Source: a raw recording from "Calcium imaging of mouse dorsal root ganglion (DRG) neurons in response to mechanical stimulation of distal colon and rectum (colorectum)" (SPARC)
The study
The authors image sensory neurons in DRGs still connected to the distal colon and rectum (colorectum), ex vivo in warm Krebs solution, to characterise responses to mechanical and chemical stimuli and map where responding neurons lie.

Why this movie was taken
It is one of many recordings across ganglia, mice and stimuli; nobody chose it for what it shows. It films the L5 DRG of mouse 20200924 (saline group; sex not given). From the file name, the stimulus is graded colorectal distension (15 to 60 mmHg); "Lyr2" is probably a focal layer. VGLUT2 neurons express GCaMP6f (brighter when calcium rises); only a small share of a ganglion's neurons serve the colon. Left: widefield fluorescence, reduced in size. Right: the same field, aligned, showing rise over baseline relative to surroundings (black none, white 6%), lightly smoothed; it hides field-wide changes, and movement, focus shifts, drifting debris or dust can light it up. 175 frames, one kept in 7 of 1225, so brief events can be missed. No time stamps, stimulus onset times or scale; complete recordings in this series last about 30 to 35 s.

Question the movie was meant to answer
Do any neurons in this ganglion change their calcium signal during colorectal distension, and if so, which and when?

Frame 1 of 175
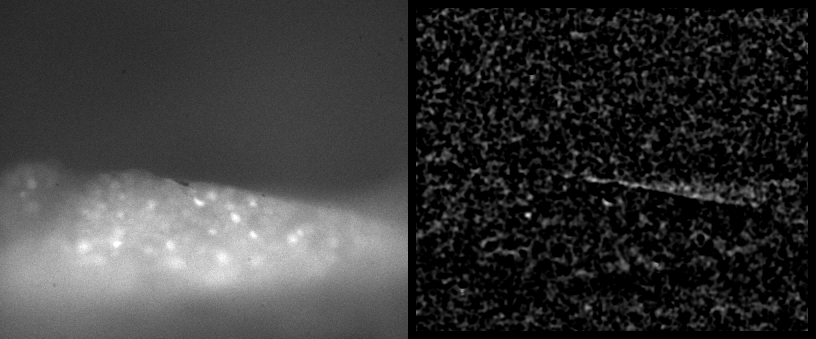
The L5 dorsal root ganglion houses the cell bodies of sensory neurons, each sending one axon branch to the periphery and another into the spinal cord. A few of these neurons should innervate the colorectum; most supply skin, muscle and other targets. When distension stretches the gut wall, mechanically gated channels in colonic endings depolarise them. Action potentials travel along the axon and can invade the soma, where voltage-gated calcium channels open and GCaMP6f brightens within a fraction of a second, then dims as calcium is pumped out or buffered. VGLUT2 marks glutamatergic neurons, which include most sensory neurons, so silence here would be informative only for the cells in focus.

At this moment the ganglion appears to be near rest. A few dozen somata stand out against the diffuse glow of out-of-focus neurons and fibres; their unequal brightness probably reflects indicator expression, depth and resting calcium, and by itself does not show firing. The change map shows no convincing soma-shaped rise. Its strongest feature follows the ganglion's free margin, as expected from slight tissue displacement, and the small crescent beside a bright soma just beneath that margin is probably displacement too, though weak activity cannot be excluded from one frame.

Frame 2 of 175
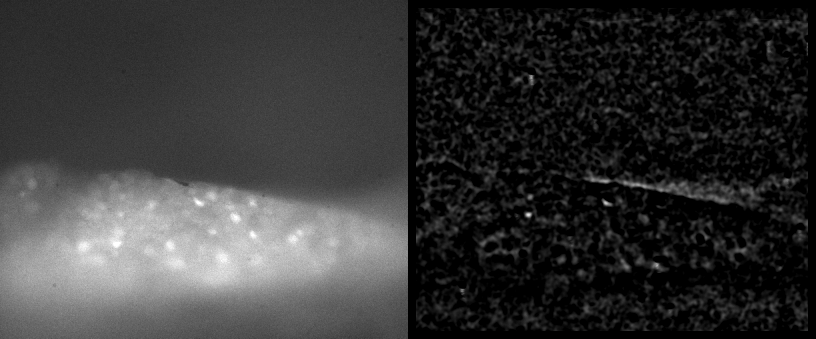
The ganglion remains close to rest, with no neuron showing a new calcium rise that would mark the arrival of a distension-evoked volley. The somata keep their relative brightness, while the rise along the free margin looks more continuous and a faint line appears along the edge of the neighbouring lobe. The ganglion has not measurably moved since frame 1, so these edges more probably show that the tissue sits slightly away from the position or focus that sets the baseline than that anything has just happened to it.

My first note overlooked a compact, roughly soma-sized spot among the upper somata, on the side toward that lobe; it was already present and persists here at the same level. It could be a neuron whose calcium is above its own baseline, perhaps from ongoing firing, but displacement of a bright cell would look similar. The crescent beside the bright soma under the margin also persists, still fitting displacement best. A later decay or repeated rises in the compact spot, independent of the margin, would favour neuronal activity.

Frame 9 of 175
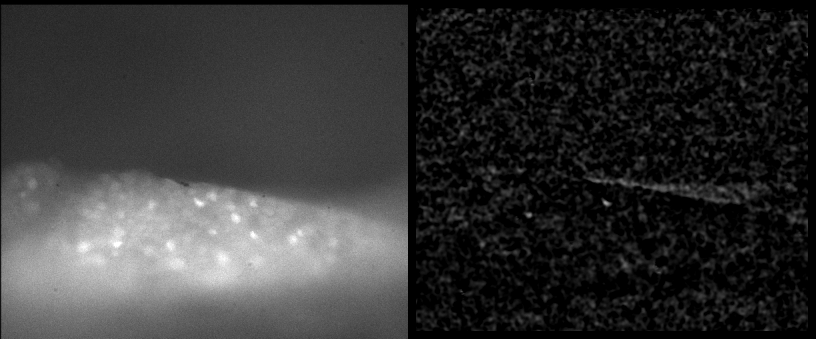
The gut is probably stretched for the first time at the end of this interval, and no neuron answers it yet. After holding still, the ganglion begins an abrupt slide at about frame 8, reaching roughly half a soma diameter by frame 9. A sister recording of this ganglion jumps at almost the same frame, which points to the timed stimulus pulling on the attached nerve rather than to chance drift. In this preparation, computer-controlled valves deliver distension in 5 s steps of 15, 30, 45 and 60 mmHg (PMC6513768), so this would be the 15 mmHg step.

The one neuron-like candidate, the compact spot among the upper somata, loses signal instead. It stays bright at first, dims a little, then drops sharply with the slide, together with the fainter spot beside it. A soma clearing calcium after firing could dim over this 1 to 1.5 s, at the usual recording length. But the margin and the crescent weaken in the same frames, so displacement or a focus change is the better explanation.

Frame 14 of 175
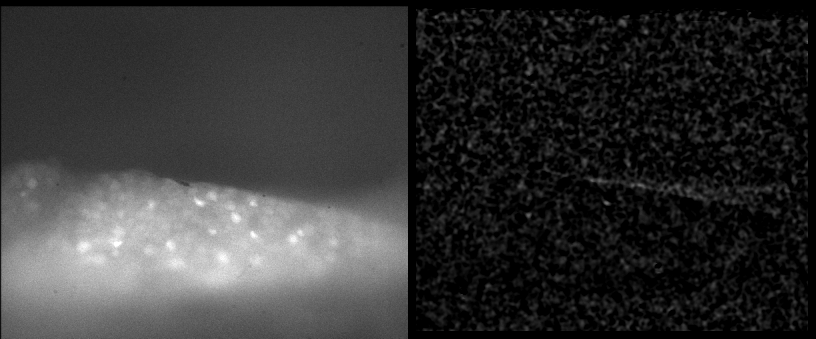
The ganglion settles into its new position, about 0.7 soma diameters from where it started, probably with the colorectum held at the first, 15 mmHg step. No soma brightens on its own, and the neurons keep their relative brightness. A low-threshold stretch afferent would be expected to start firing at this pressure, so none seems to lie in focus here, or its spikes are too few to detect.

The compact spot among the upper somata fades by about a fifth more over this interval, counting from frame 10. A soma recovering from firing would fade like this, but the margin and the crescent beneath it fade over the same frames and then level off as the tissue stops moving. The three are still declining together, which favours displacement or focus over calcium clearance. Slow bleaching may add a little to the trend.

The crescent keeps its narrow shape along one side of the bright soma, as a shifted bright edge should.

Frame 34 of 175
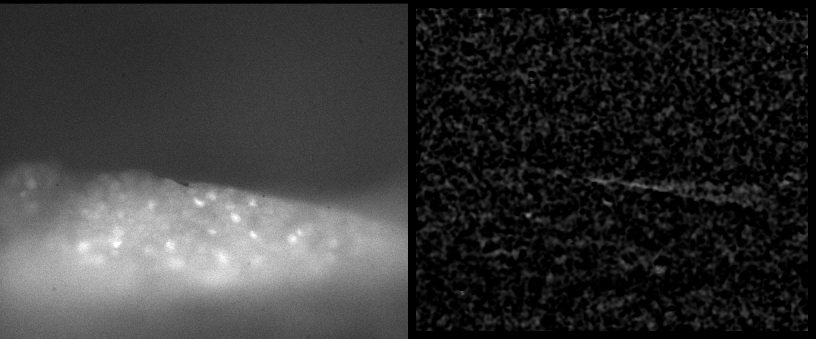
The gut is probably held at its first distension step and then released, and no neuron responds to either. The ganglion stays still at its displaced position until frame 31, then slides about halfway back at frames 32 to 33. From the first slide at frame 9, that hold lasted about 23 frames, or 4.5 to 5 s at the usual recording length, matching the 5 s step used in this preparation (PMC6513768). Colonic neurons are rare in this ganglion: that study found only 7 of its 791 colorectal afferents in L5, all high-threshold, so silence at 15 mmHg is expected.

With the release, the margin strengthens, faint patches appear among the upper and lower somata, and the compact spot and the crescent brighten again. Neurons serving different targets have little reason to brighten in step with a tissue edge as stretch ends. Their return as the tissue moves back toward its starting position shows that these signals follow position, which counts against my reading of the spot as a soma recovering from firing.

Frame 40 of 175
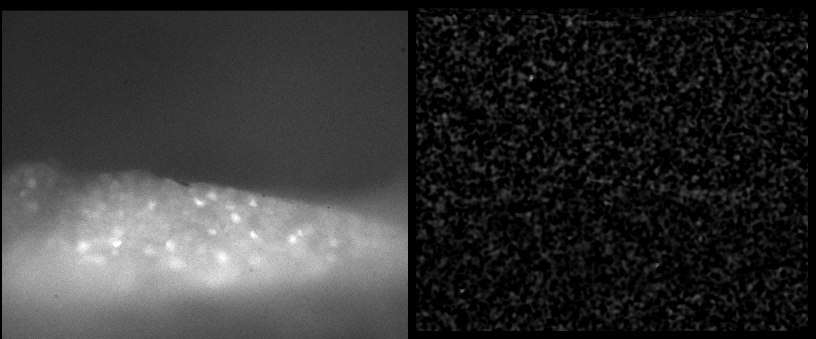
The second distension step, probably 30 mmHg, begins at frame 40, and no neuron has yet answered it. The ganglion rests for about 1.2 s at the usual recording length, then slides in a single step to a position farther from its start than during the first stretch. The sister recording of this ganglion and a recording from another mouse jump at this point too, as a shared stimulus schedule would produce.

The compact spot among the upper somata and the crescent beneath the margin sharpen while the gut is released, then weaken and nearly disappear with the slide, along with much of the margin. A soma usually clears calcium over several hundred milliseconds or more, and there is no reason for firing to stop just as the gut is stretched. Loss in step with the slide means that these marks belong to the tissue's resting position or focus. My earlier reading of the spot as a neuron recovering from firing is therefore probably wrong. A neuron driven by this stretch should brighten over the next second and stand apart from the margin.

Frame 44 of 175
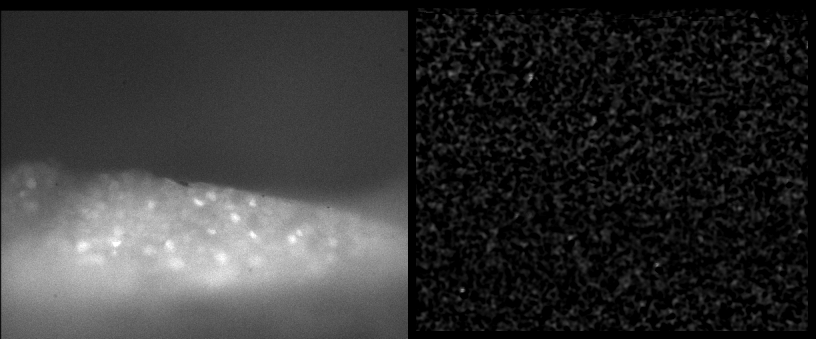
The gut is probably held at its second distension step, and no soma shows a calcium rise in the first 0.8 s or so at the usual recording length. The ganglion stays still in its displaced position. The compact spot among the upper somata and the crescent beneath the margin remain absent, and the last trace of the margin fades. Because they vanish exactly when stretch should be recruiting neurons, they behave as signs of tissue position, not as stretch-driven firing.

The clearest marks in the change map lie over dust, one of them in the bath beyond the ganglion, where there are no neurons; they appear because the tissue has slid relative to the optics. A tiny mark beside one of the lower somata appears alongside them and is no broader than an edge effect, so I would not call it a response. A high-threshold afferent could still begin firing later in the step, and sparse spikes, or colonic neurons outside this focal layer, would go undetected.

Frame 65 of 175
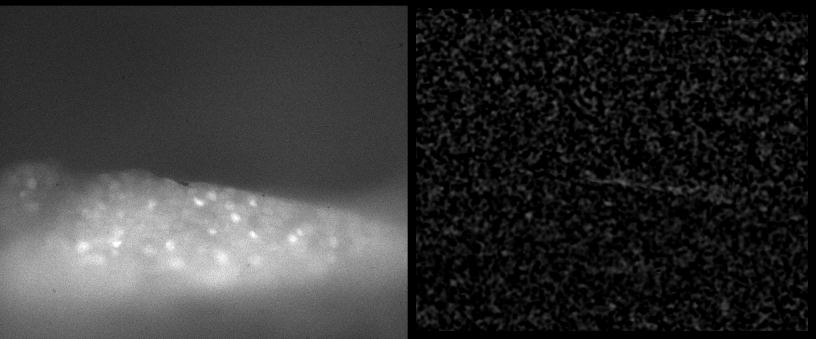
One neuron probably fires here, the first convincing candidate in this recording, while the gut is probably held at its second, 30 mmHg step. A compact signal appears just beneath the free margin, beside one of the bright upper somata. It starts at frame 46, climbs to about 6% above its surroundings by frames 48 to 50, and is gone by 54 or 55, about 1.5 s in all at the usual recording length. It matches its neighbours in soma size, stays in place, and rises while the ganglion is still, so displacement, focus change or drifting debris are poor explanations. Calcium entering a dim soma during a short burst, then being pumped out, fits well.

The signal begins about 1.2 s after the step and ends well before release. Earlier L5 colorectal afferents in this preparation were all high-threshold, responding from 30 mmHg (PMC6513768), so a colonic cell that adapts quickly is possible. Spontaneous firing, or a neuron serving another target, is equally possible.

The bright soma toward the tapering end is weakly raised through the same hold. It dims at frame 65 as the ganglion slides back and the margin returns, presumably on release, so that change follows movement.

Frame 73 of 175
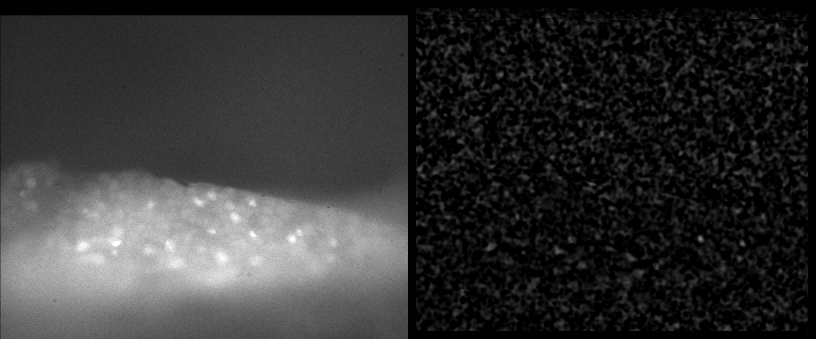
The gut is probably released for about 1.5 s, then stretched a third time at frame 73, and no single neuron shows a calcium response I can separate from the resulting movement. While the ganglion rests near its starting side, the margin, the crescent beneath it and the compact spot among the upper somata strengthen together. They weaken at frame 72 and are essentially gone by 73, when the ganglion slides farther than in either earlier step. Their return on release and loss on stretch repeats frames 32 to 40, confirming them as signs of position.

At frame 73, small soma-sized rises appear over several lower somata, most clearly toward the tapering end of the ganglion. This would be the 45 mmHg step, so recruitment of high-threshold afferents is possible in principle. But many already bright cells rising within the same step as the slide better fits somata moving into sharper focus or stronger light; so few colorectal afferents lie in L5 that several appearing at once would be surprising. The candidate at frames 46 to 53 does not fire at this onset.

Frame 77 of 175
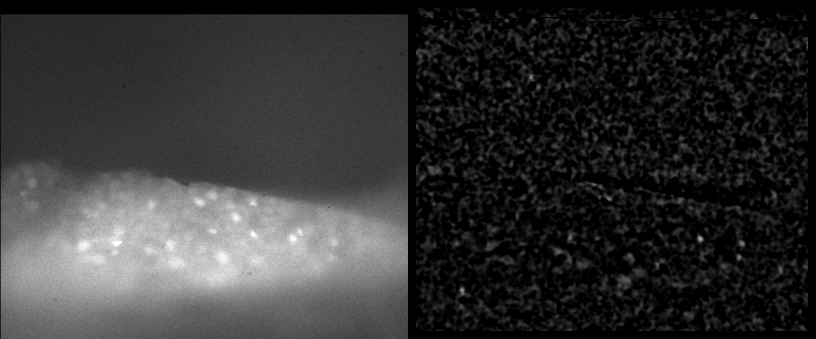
The gut is probably held at its third distension step, and the ganglion stays at its new position with no calcium response that can be separated from the shift. Several lower somata that rose at frame 73 remain raised for about 0.8 s at the usual recording length. The clearest is the bright soma toward the tapering end, with smaller companions beside it and broader, fainter patches among the deeper cells.

A tonic stretch afferent would also hold a plateau during the step, so persistence alone cannot decide. Several points favour position: these somata rise together and by similar amounts, they include deep blurred patches, and the bath dust mark strengthens with them. The crescent has also switched to the opposite side of its bright soma, as expected when a bright cell lies on the other side of its average position. Firing in the tapering-end soma remains possible; a fall while the ganglion stays displaced would favour it. The candidate at frames 46 to 53 stays silent.

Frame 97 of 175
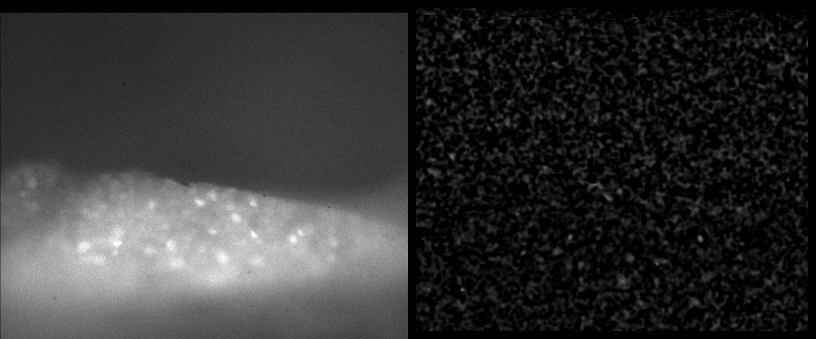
The gut is probably held at its third step until release begins at frame 97, and the neurons show no response that stands apart from the ganglion's position. The step has lasted about 24 frames since frame 73, close to 5 s at the usual recording length, much like the two before it. Throughout the hold, the bright soma toward the tapering end, its companions and several lower somata stay raised, with only flicker around a steady level. By frame 97 they have dimmed with the margin, the crescent and the bath dust mark, as the ganglion starts to slide back.

A stretch afferent would usually fire hardest as pressure rises and then adapt, whereas these cells show neither an early peak nor a decline. The tapering-end soma seems brightest around frames 90 to 94, but its signal there is no higher than its displacement predicts. It falls only when the tissue moves, so tonic firing in this cell looks unlikely. The high-threshold L5 afferents described before responded at 45 as well as 30 mmHg (PMC6513768), yet the candidate at frames 46 to 53 gives no clear second response, which weakens its claim to be one.

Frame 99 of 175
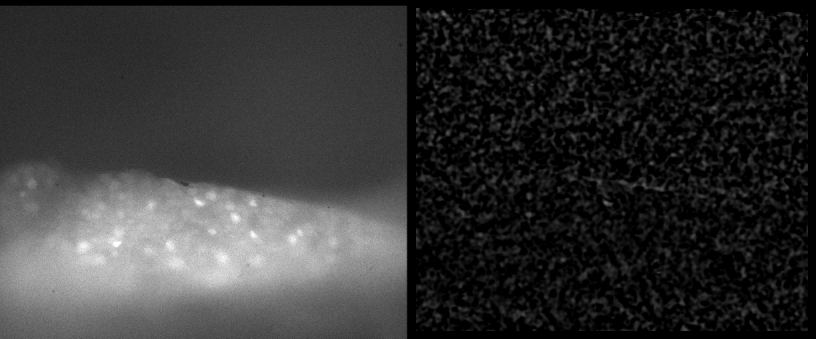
The gut's release from the third step is probably completed here, and the neurons end the interval with no detectable response. The ganglion slides most of the way back by frame 99. The bright soma toward the tapering end, still faintly raised at frame 97, falls into the flicker by 98 together with the other raised lower somata. That takes about 0.2 s at the usual recording length. Calcium clearance from a large soma is usually slower, but so little signal remained that speed alone cannot decide. The shared loss as the tissue moves is the stronger sign that these cells left a displaced position or focus rather than stopped firing.

At frame 99 the crescent is back on its original side of the bright soma, and a stretch of the margin and the compact spot return with it, without the lower somata. These are the marks seen whenever the gut was released before, so the ganglion has returned close to its resting position. The candidate at frames 46 to 53 stays silent.

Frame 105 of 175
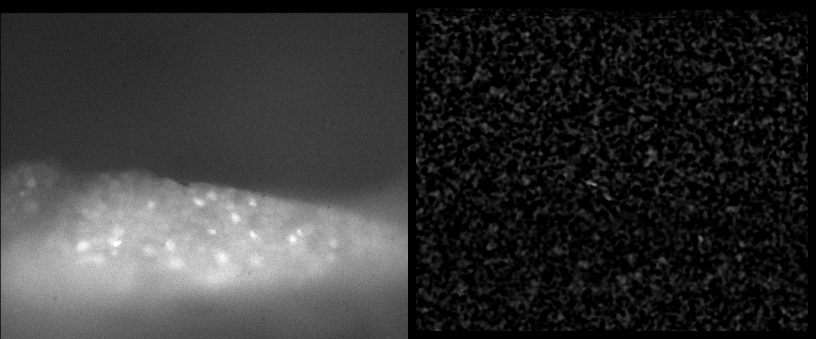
The gut is probably at rest until frame 104, and the fourth distension step begins at 105, with no neuron showing a calcium rise that stands apart from the movement. For about a second after the third release, at the usual recording length, the margin, the crescent and the compact spot hold at their resting-position strength while the lower somata stay within the flicker. They weaken at frame 104. At 105 the ganglion slides abruptly, these marks disappear, and thin streaks form on the opposite side of the bright soma and beside the debris on the tissue edge.

In that same step the bright soma toward the tapering end shows a small new rise, accompanied by the dust mark in the bath. This repeats frame 73, as expected of a cell re-entering a sharper or brighter position. The rest of about 8 frames between steps matches the earlier ones, so the slides keep the timing of a programmed stimulus. A burst coinciding with the slide cannot be excluded from one frame. The candidate at frames 46 to 53 stays silent.

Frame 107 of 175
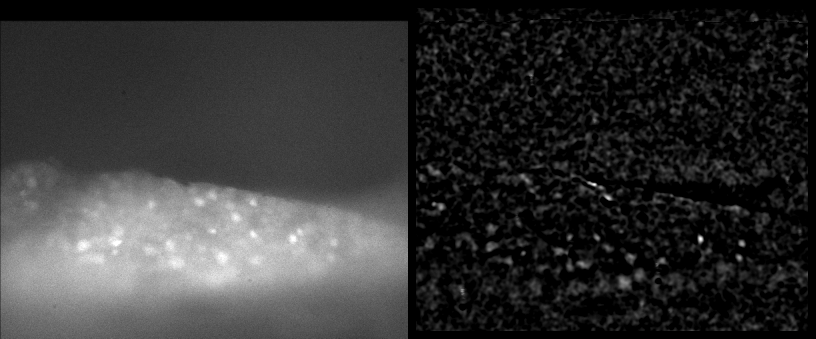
The gut probably reaches its strongest stretch, the 60 mmHg step, and many neurons brighten together rather than a few firing separately. The ganglion completes its largest slide by frame 106, now more than two soma diameters from its starting position. Within that step (about 0.2 s at the usual recording length), the tapering-end soma strengthens, two smaller somata beyond it rise, and so do lower somata across the ganglion and broader patches among deeper cells. By 107 the tissue is still and the same pattern holds.

Colonic afferents are sparse in L5, so even a 60 mmHg volley should pick out very few cells. The rises are also graded with how far the tissue has moved: the same somata were weaker at frame 73, when the slide was smaller. The bath just outside the margin darkens as the lower somata rise, and the crescent reappears on the far side of its soma. A change of focus and position is therefore the better explanation, although pressure-graded firing in the tapering-end soma could be hidden within it. The candidate at frames 46 to 53 shows no clear return.

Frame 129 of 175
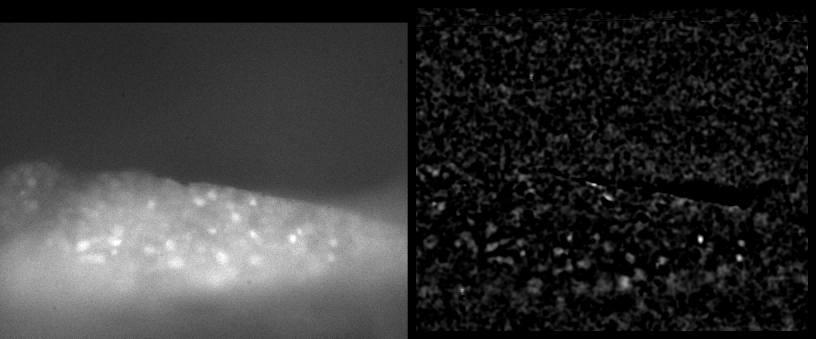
The gut is probably held at its strongest distension step for about 4.5 s at the usual recording length, and no neuron adds a separable calcium response. The ganglion barely moves. The tapering-end soma, its two smaller companions and the lower somata stay raised at nearly the same level, with only frame-to-frame flicker. The crescent, the margin and a small mark in the bath, where there are no neurons, persist with them.

A tonic stretch-sensitive afferent could also hold a plateau, because steady firing balances calcium entry against clearance. Independent neurons would, however, be expected to adapt or fluctuate at different rates, whereas these somata and a deep blurred patch share almost the same rise and show no adaptation at all. Such a uniform plateau, shared with non-neuronal marks, fits displacement better. Sustained firing in the tapering-end soma, still the brightest of these cells, remains possible but unproven.

A high-threshold colonic neuron should be active at this pressure, yet the candidate at frames 46 to 53 does not clearly return.

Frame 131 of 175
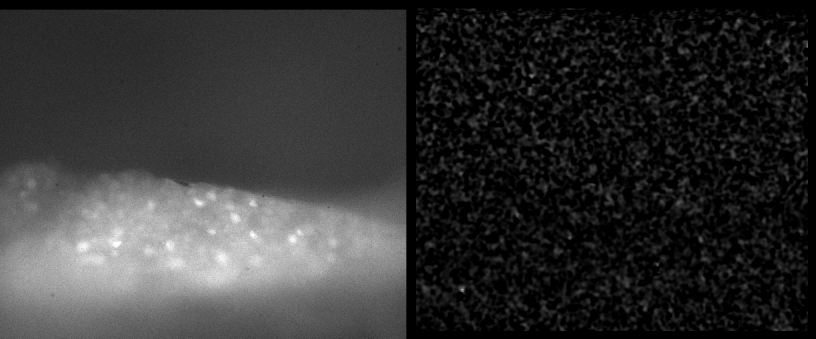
The gut is probably released from its fourth and strongest step, and all the raised neurons lose their signal together, leaving no separable distension response. The ganglion slides back over frames 130 and 131. The tapering-end soma, its two companions and the lower somata dim markedly at 130, along with the margin, the crescent and the dark bath band, and by 131 nearly all have fallen into the flicker. Calcium clearance should differ between independent neurons, so a shared loss within about 0.4 s, at the usual recording length, makes tonic firing behind the long plateau unlikely.

The ganglion has now made four slides, near frames 9, 40, 73 and 105, each held for about 23 to 25 frames and each carrying the tissue farther than the last. Four holds of roughly 5 s with growing displacement match the four pressure steps of this preparation (PMC6513768). The tissue's movement therefore probably serves as a record of the stimulus itself: each filling of the colorectum pulls the attached nerve and ganglion.

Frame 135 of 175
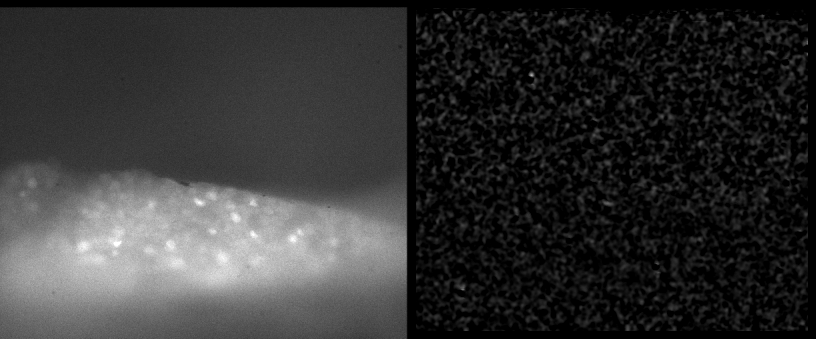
The gut has probably been released, and the ganglion's neurons stay at rest: for about 0.8 s at the usual recording length, no soma rises above the flicker. The tapering-end soma, its companions and the lower somata remain dim after the collapse at frames 130 to 131. Stretch afferents can stop promptly when pressure is removed, so this silence alone does not exclude firing during the step, but no cell shows the lingering decay that a strongly driven soma might.

The ganglion has slid most of the way back but still sits about 0.8 soma diameters from its starting position, farther than after the earlier steps. The gut or nerve may be slow to recover from its largest stretch, though this is a guess. As the slide ends, the thin crescent reappears on its original side of the bright soma under the margin, from about frame 131 onward, still fitting an edge effect, and the dust marks change without any neuron following.

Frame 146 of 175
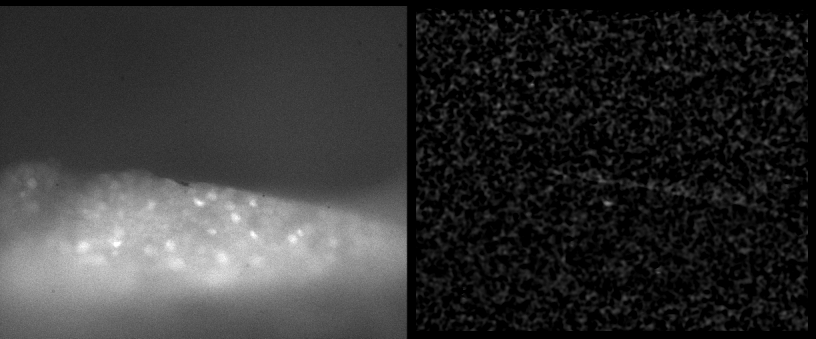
The ganglion's neurons stay at rest for roughly another 2 s at the usual recording length, and no soma shows a calcium rise. The tapering-end soma and the lower somata remain within the flicker of the change map. A neuron with a lasting after-discharge following the strongest stretch should stand out here, and none does.

What changes is the tissue's position, and only slightly. The free margin reappears faintly and unevenly from about frame 137 and forms a more continuous line by 146, while the crescent beneath it persists and the dust mark in the bath fades. The ganglion is creeping slowly back toward its starting position, without the abrupt slide that opened each earlier step. The rests between earlier steps lasted only about 8 frames, and this one is already about twice as long, so the stimulus has probably ended after four steps. The slow creep probably reflects the stretched gut or nerve recovering, though neither can be seen. The candidate at frames 46 to 53 shows no clear return.

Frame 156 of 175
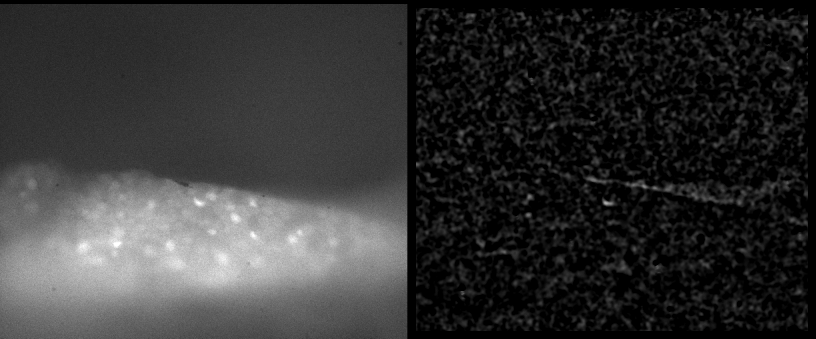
The ganglion keeps creeping back after the last stretch, and its neurons give no response that stands apart from the movement. Over roughly 2 s at the usual recording length, the free margin brightens in gradual steps, and a faint wedge of glow spreads into the bath beside the tapering end, where there are no somata. At frame 107 the bath just outside the margin darkened as the lower somata rose. Now it brightens while those somata stay near the flicker, because the tissue is moving the opposite way, toward its starting position and slightly softer focus.

Near the end, the compact spot among the upper somata returns weakly, a thin streak appears beneath a bright lower soma, and the dust mark below the ganglion reappears. The spot was bright in the opening frames, before any stretch, and faded when the ganglion slid away, so its return as the tissue comes back fits position rather than firing. Weak firing in it cannot be excluded. The candidate at frames 46 to 53 shows no clear return.

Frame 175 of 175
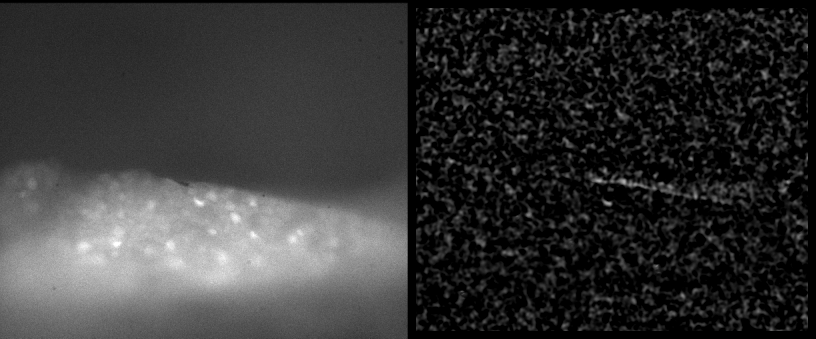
The ganglion's neurons end the recording much as they began it, with no soma building a calcium response over this last 3.5 s or so at the usual recording length. No further stretch seems to come, since the ganglion stays within about a third of a soma diameter of its starting position. The compact spot among the upper somata stays weakly raised with a fainter neighbour, while the margin and crescent persist and the bath dust mark flickers. That combination resembles the opening frames, as expected when the tissue returns to the same position. The recurrence rules against a neuron pair quietening after firing as the cause of the early fade. At 175 flicker rises even over the bath, so the spots' loss there says nothing about calcium.

Across the movie, only the brief signal at frames 46 to 53 remains a plausible single-neuron response. It falls within what was probably the 30 mmHg step, but its absence at the two stronger steps leaves spontaneous firing at least as likely. Colonic afferents may lie outside this focal layer, or fire too sparsely, or briefly, to be seen here.

